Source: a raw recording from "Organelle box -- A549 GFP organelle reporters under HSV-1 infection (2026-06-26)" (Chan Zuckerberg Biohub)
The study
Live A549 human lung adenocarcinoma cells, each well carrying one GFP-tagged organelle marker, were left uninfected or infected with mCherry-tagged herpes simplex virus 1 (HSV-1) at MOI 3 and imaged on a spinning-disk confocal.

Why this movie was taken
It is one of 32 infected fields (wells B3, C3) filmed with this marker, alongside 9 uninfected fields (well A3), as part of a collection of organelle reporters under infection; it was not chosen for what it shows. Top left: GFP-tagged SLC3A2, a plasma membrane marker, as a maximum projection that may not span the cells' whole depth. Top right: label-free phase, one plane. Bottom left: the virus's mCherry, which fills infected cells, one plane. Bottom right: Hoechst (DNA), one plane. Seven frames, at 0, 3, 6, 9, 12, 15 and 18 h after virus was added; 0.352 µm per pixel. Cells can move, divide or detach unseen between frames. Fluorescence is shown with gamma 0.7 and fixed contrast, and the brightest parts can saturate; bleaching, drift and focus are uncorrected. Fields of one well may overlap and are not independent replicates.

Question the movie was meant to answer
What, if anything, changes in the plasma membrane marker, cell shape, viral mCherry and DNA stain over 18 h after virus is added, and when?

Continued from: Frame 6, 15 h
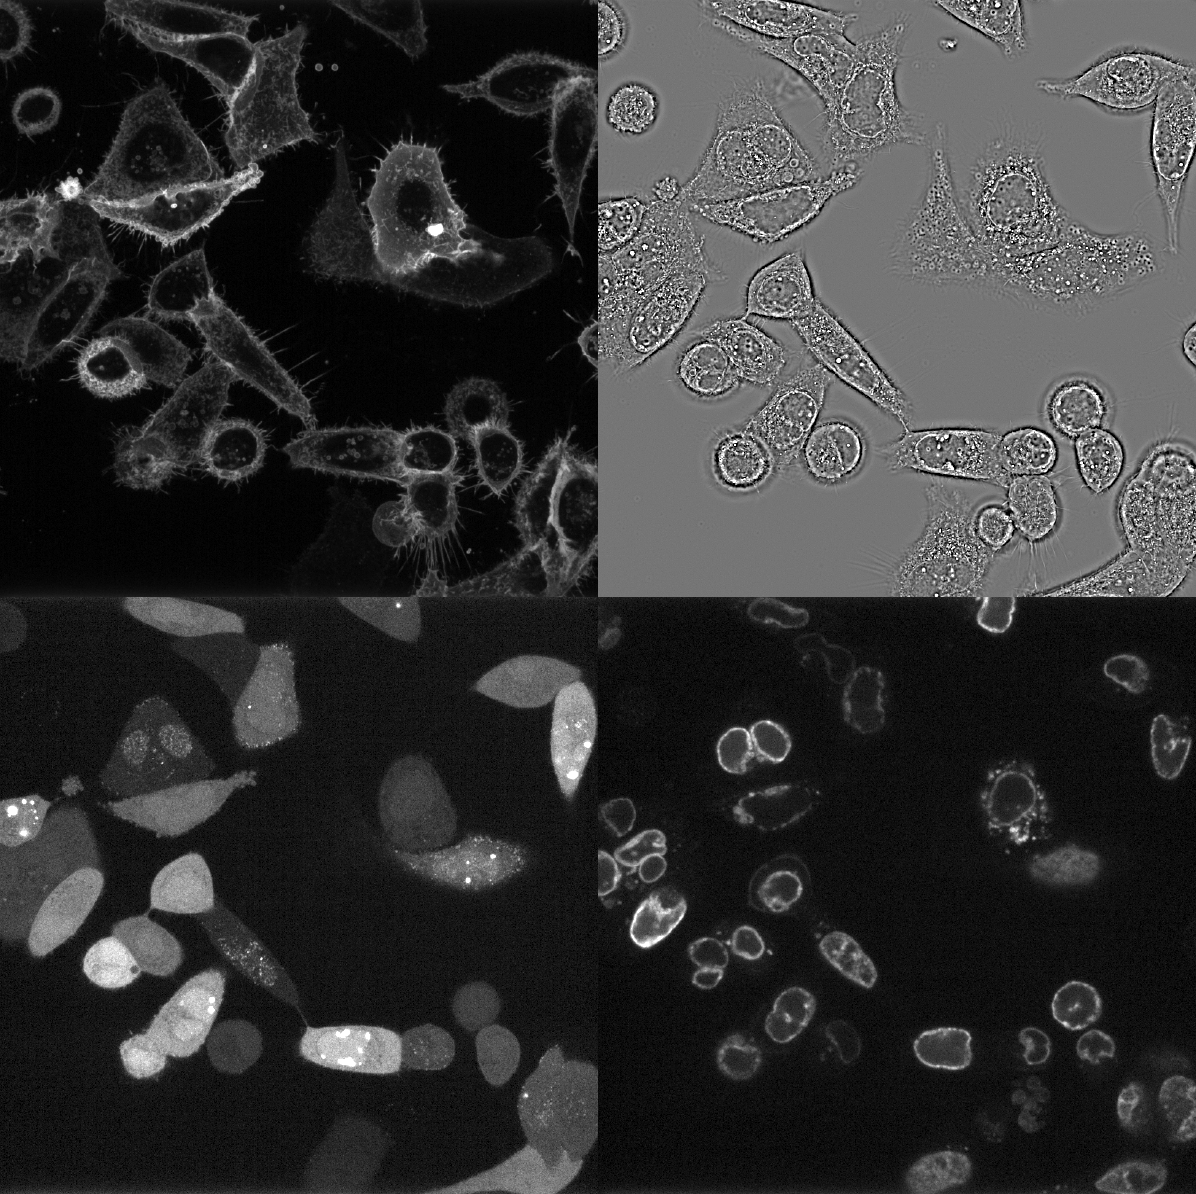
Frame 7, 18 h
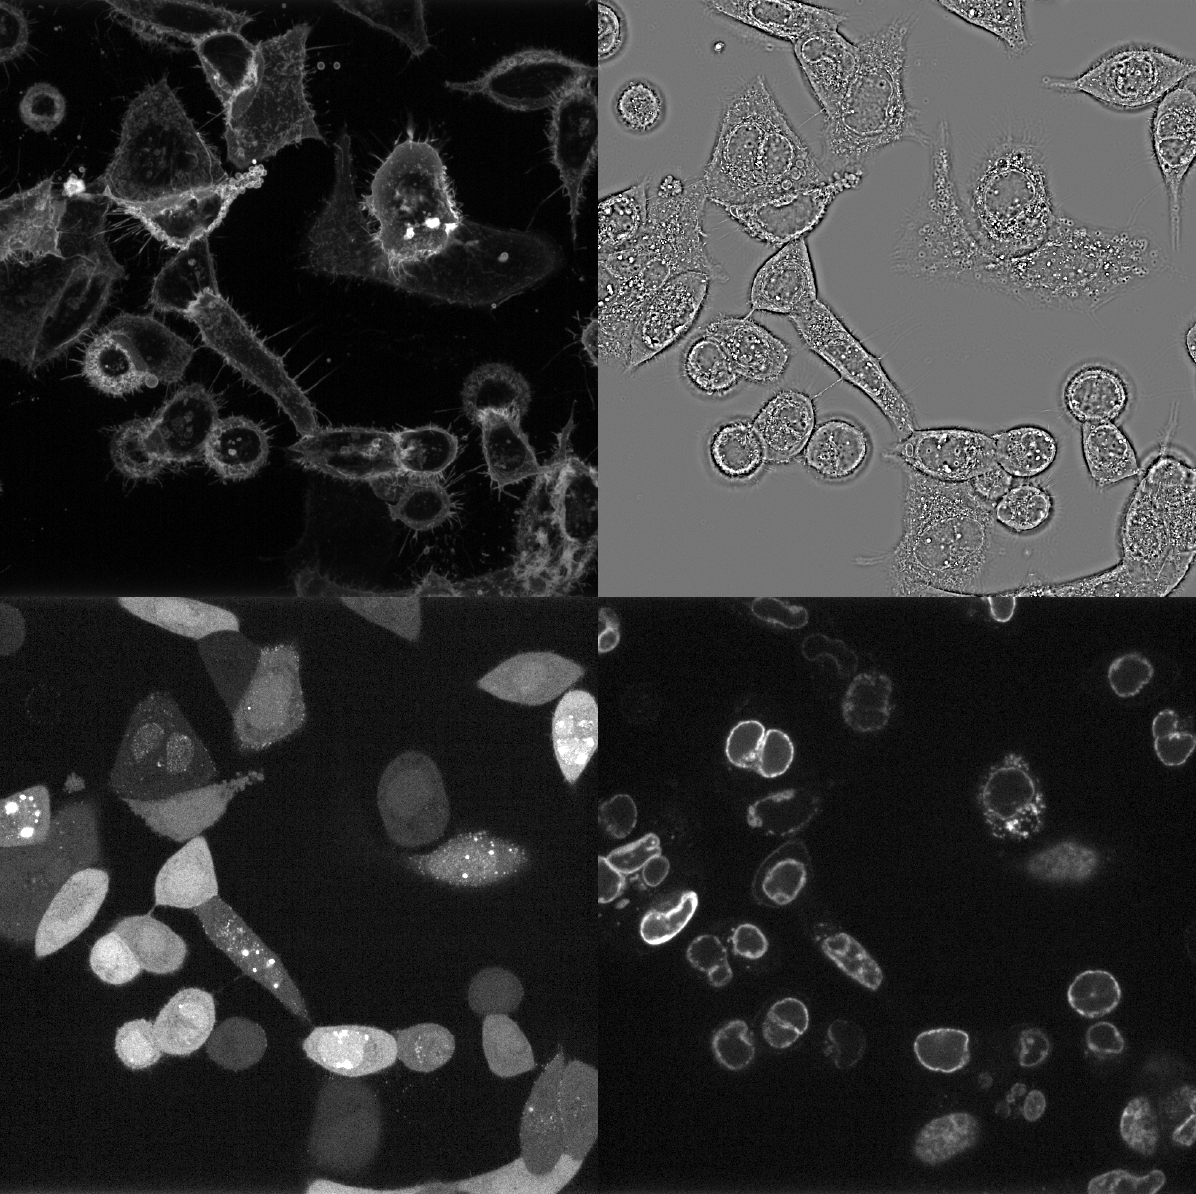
Late infected cells are now repeating steps the leaders took earlier. In the spindle cell, mCherry fill rises and many fine granules give way to fewer, larger bodies over a nucleus whose chromatin is broken by larger dark gaps. Viral compartments probably enlarge and merge there, pushing host DNA aside, although aggregation could also coarsen the granules. The right-edge cell brightens further, and its nucleus again shows the two rimmed lobes seen at 12 h, so this is not a new division. The flat lower cell gains reporter but keeps mottled chromatin.

Shape still varies independently: the elongated lower-left cell rounds, the crescent cell bunches up around its beaded, blebbing tip, and the left-edge cell flattens. The mCherry-negative spiky cell's DNA is now separate small bodies, one in a detached fragment, which favours apoptosis.

SLC3A2 still coats cell borders, but more dimly: its brightest membrane has lost roughly 30% of its signal since 6 h, while the covered area hardly changed. Uninfected fields show no such consistent fall, so bleaching alone is unlikely; reduced synthesis under host shutoff, internalisation or thicker cells could contribute. The upper-central cell contracts and gains bright internal SLC3A2 bodies, probably internalised or folded membrane.

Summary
SLC3A2 (CD98hc) marks the surface through which A549 cells import amino acids and tune integrin adhesion. HSV-1 is known to enter there, then express its genes and replicate in the nucleus. At 0 h most cells were spread and mCherry was at background. By 3 h cells were retracting, and by 6 h the central patch had split into rounded cells on retraction fibres, mostly before mCherry was detectable; uninfected fields instead kept spreading and dividing. Reporter became clear in several cells at 6 h and in many more at 9 h, then strengthened through 12–18 h, with late cells still joining. Hoechst-rimmed, dark-centred nuclei appeared in infected cells from 6 h and were common by 9–12 h, probably because replication compartments displaced host chromatin. From 9 h some cells carried clear mCherry granules or large bodies within or over their nuclei. Shape moved both ways: some cells respread from 9 h, while others rounded or blebbed late. SLC3A2 stayed on rims and fibres throughout but dimmed gradually.

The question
The movie and its controls answer this largely. Viral mCherry is at background at 0 h, detectable in one cell at most at 3 h, clear at 6 h and widespread by 9–15 h; it stays absent from three uninfected fields. Chromatin shifts to the nuclear edge at 6–18 h: by an edge-to-centre measure, rimmed nuclei go from none at 0 h to about half at 9 h and two-thirds at 15–18 h, against at most 2% in two uninfected fields. Single nuclei remain uncertain in one plane. Cell shape changes most at 3–6 h, ahead of most reporter signal: SLC3A2-covered area falls from 65% to 42% of the field by 6 h and then holds, while it rises in every uninfected field checked. Later shape varies independently of the reporter. SLC3A2 shifts from covering cell faces to outlining rims by 6 h, largely as cells thicken beyond the projection. Wholesale surface loss is not seen, but the brightest membrane loses about 30% from 6 to 18 h in three infected fields and shows no consistent fall in uninfected ones. Bleaching alone is therefore unlikely, although growing uninfected cells may replace bleached protein better than cells under host shutoff. The changes go with the infected wells; whether viral gene expression or another part of the inoculum starts the early rounding is not resolved.

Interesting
1. The binucleate cell shows chromatin rims and mCherry granules in both nuclei while its cytoplasmic fill is weak (9–18 h). Shared cytoplasm may synchronise infection, and granules may mark viral structures before the reporter accumulates, or aggregates of the tagged protein. The pattern is clear, but it is one cell. Test: image many binucleate cells every 10 minutes, then stain for ICP8 and capsid.

2. The flat cell beside the upper-central cell is mCherry-positive from 6 h and has granules over its nucleus by 9 h, yet that nucleus never becomes rimmed. Replication may be stalled there, or the focal plane may miss the rim; the nucleus is blurred at 15–18 h. Confidence is low to moderate. Test: Hoechst z-stacks with viral DNA labelling.

3. The upper-central cell gathers a bright SLC3A2 whorl of threads at 3 h, which becomes a compact body by 6 h, before clear mCherry, with further bodies by 18 h. These may be surface folds that are later internalised, and origin from infection is uncertain. Test: z-stacks with surface-only anti-CD98 labelling, endosomal markers and uninfected controls.

